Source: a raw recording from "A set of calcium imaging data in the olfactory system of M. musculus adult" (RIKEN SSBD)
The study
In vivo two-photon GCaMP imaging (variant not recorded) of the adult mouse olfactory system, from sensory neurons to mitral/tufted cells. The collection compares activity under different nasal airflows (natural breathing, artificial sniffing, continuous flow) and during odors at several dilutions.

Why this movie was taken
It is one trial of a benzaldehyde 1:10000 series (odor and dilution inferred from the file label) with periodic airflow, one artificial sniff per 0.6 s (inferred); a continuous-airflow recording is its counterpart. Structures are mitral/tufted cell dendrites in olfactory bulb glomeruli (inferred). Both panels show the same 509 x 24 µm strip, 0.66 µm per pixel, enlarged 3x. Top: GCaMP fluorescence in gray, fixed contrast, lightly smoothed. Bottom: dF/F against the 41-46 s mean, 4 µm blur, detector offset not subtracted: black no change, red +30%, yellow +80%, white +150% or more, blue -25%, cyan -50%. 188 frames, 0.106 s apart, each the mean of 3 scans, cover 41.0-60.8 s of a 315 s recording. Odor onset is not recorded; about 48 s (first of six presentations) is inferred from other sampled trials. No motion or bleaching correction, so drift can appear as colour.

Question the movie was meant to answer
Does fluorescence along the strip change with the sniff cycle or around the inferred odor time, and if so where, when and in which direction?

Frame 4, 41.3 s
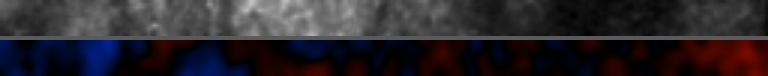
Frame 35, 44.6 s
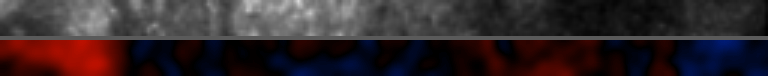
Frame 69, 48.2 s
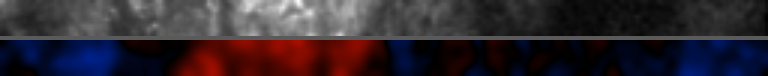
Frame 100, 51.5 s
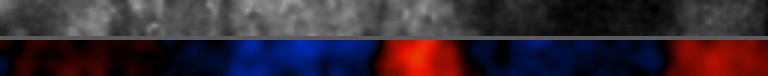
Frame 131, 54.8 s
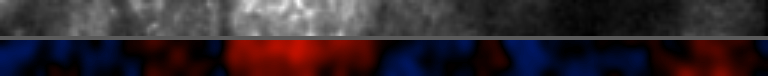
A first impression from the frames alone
The glomeruli best paced by airflow lose their sniff transients while other glomeruli respond to odor. Frames: from about 48.95 to 50.2 s the brightest patch stays 20-35% below its mean, at times below its usual sniff trough, and misses two peaks. The far end also loses its peaks while the neighbour and dim neuropil rise very strongly. Small sniff-interval ripples persist in the suppressed patch, so airflow probably continued. Established: suppression of mitral/tufted cells can come from interglomerular or granule-cell inhibition, or from reduced sensory input. Inference: odor may cancel airflow drive selectively in mechanically driven glomeruli, for example by antagonism at the receptor or presynaptic inhibition. Both suppressed regions share strong airflow coupling although they are separated by an excited region, so distance alone does not explain which are silenced.

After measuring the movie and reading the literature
Odor switches off airflow-driven activity in two patches
In one odor presentation in one mouse olfactory bulb, two patches that normally light up with every puff of air through the nose nearly stopped or weakened for two puffs while tissue between them responded strongly to the odor; why this happened was not tested.

No repeat, airflow trace, sensory-axon recording or drug block was available, so the cause of what follows is untested. The counts are small: one odor presentation, with 2 of 6 outlined regions suppressed.

During artificial sniffing, patch C and far end F follow each air pulse strongly. When the odor reaches the strip at about 49 s, D and E between them brighten at least four- to five-fold and the left end A also rises. For two sniffs C almost stops following the airflow: both peaks fall from about +0.30 to -0.30, well below all 30 other peaks, and its swing shrinks by about 78%. F loses 57% and then 36% of its swing. Both recover at the next sniff. The first reader was right in substance, but F is weakened, not silenced. Motion, clipping, scaling and offset do not produce the effect. Three-scan averaging affects every sniff alike. Choice of this excerpt from six presentations is a limit that I cannot remove.

Under continuous airflow C and F stay at their means during the odor (z = -0.2 and +0.5). A loss as large as C's would have been detected there in every window, a 50% loss in 89% for C and 59% for F, a 25% loss rarely. So a large suppression is absent in that trial. This does not settle mechanism. After gain correction, odor excitation in continuous flow is only about 0.7 of the periodic value in E and about 0.5 in A and D, with D clipped. My first draft called these near-equal; that was wrong. Weaker excitation could recruit less lateral inhibition. A slight dip of C with E in continuous flow (r = -0.73) points the same way.

A weaker air pulse during odor is also open. C's remaining ripple is no larger than in continuous flow, so it proves nothing. F's ripple is (0.253 against 0.049), so some pulse continued, though at unknown strength.

The nearest paper that I opened, PMC8059884, reports suppressed mitral/tufted calcium with reduced glutamate, favouring less excitatory drive. PMC11908152 favours interglomerular inhibition. PMC6597857 notes that visible suppression depends on baseline activity, which may explain why the best-paced regions stand out. What remains new is only the one-trial airflow comparison. The probable source paper was not readable, and the file label suggests that its Fig. 7 or S7 plots these trials (a check gives no result). I rate this an ordinary kind of suppression, well seen once. Averaging all presentations, recording airflow and imaging sensory axons would decide between the explanations.

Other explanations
1. Interglomerular or granule-cell inhibition from excited glomeruli (about 40%). For: D/E rise at 49.05 s, about one frame before the next C/F rise is due; excitation is stronger in the regime with suppression; known phenomenon. Against: C and F show no mean drop in continuous flow although E still reaches +4.1; C's low peak at 48.62 s precedes visible D/E excitation (one peak, suggestive).
2. Odor inhibition of sensory neurons or of their release (about 35%). For: published suppressed M/T calcium usually comes with less glutamate. Against: no sensory-axon data here; GABA-B block spared suppression in print, which argues against the presynaptic GABA-B form.
3. Weaker sniff pulse or valve effect during odor (about 18%). For: no airflow trace; D/E are two-peaked in continuous flow too, so that pattern does not prove sniffing; C's residual ripple (0.071 at the sniff frequency) is no larger than in continuous flow during odor (0.108), so it is not evidence of airflow (against my earlier reading); B follows E in continuous flow (r = 0.82), so B is not a clean monitor. Against: F keeps a sniff-frequency ripple of 0.253, against 0.049 in continuous flow and at most about 0.11 at random, so some pulse continued; its phase shifts by 20 ms, slightly outside its normal -10 to +9 ms. Loss is unequal in C and F.
4. Artefact of motion, focus, gain, display (under 3%) or chance lull (under 2%): checks.
5. Visibility effect: a large baseline rhythm is what can be seen to fall. With 2 suppressed regions, selective targeting of well-paced glomeruli cannot be tested; F has the larger rhythm but loses less than C.

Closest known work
Nearest opened: PMC8059884 (passages read). Same: M/T calcium in glomeruli falls below ongoing activity during odor; authors find it nearly always accompanied by reduced glutamate and suggest sensory adaptation, receptor-level inhibition or less external tufted drive. Differs: no periodic versus continuous airflow comparison in the passages read. What is left as new: only this one-trial comparison, in which the drop is seen with sniff pulses and not with steady flow.
PMC8578712 (passages read): M/T suppression persists under GABA-B block and is eliminated by APV+NBQX.
PMC6597857 (passages read): detection of suppression depends on baseline activity; suppression was rarer there than reported at 2 Hz artificial inhalation (citing Economo 2016).
PMC11908152 (passages read): more excitation goes with more suppression in subsets of M/T glomeruli; interglomerular model.
PMC7335155 (passages read): antagonism between odors in sensory neurons, not against airflow.
PMC13116878 (passages read): airflow drives glomerulus-specific basal activity.
Inagaki et al. 2020 (title only, not opened): lead.

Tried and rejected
Withdrawn after a check: (a) 'near-equal odor excitation in both regimes' (gain-corrected about 0.7 for E, about 0.5 for A and D); (b) C's ripple as evidence that airflow continued; only F supports that.
Rejected earlier: motion, saturation or clipping in C/F and repeated frames; scatter from E as the source of F's ripple, since E is bright in continuous flow without a matching ripple in F; B as clean airflow monitor; graded relation of sniff amplitude to suppression across columns, because columns within a region are not independent.
Processing: averaging three scans (0.106 s) can lower peak heights but acts equally on all sniffs; light smoothing cannot make opposite changes over distances of tens of micrometres; dF/F scaling and offset do not create the effect. Raw scans were not available. The 20 s excerpt holds one of six presentations, so selection of a favourable trial cannot be excluded.
Searches for the source paper or an airflow-odor test like this found no direct match.

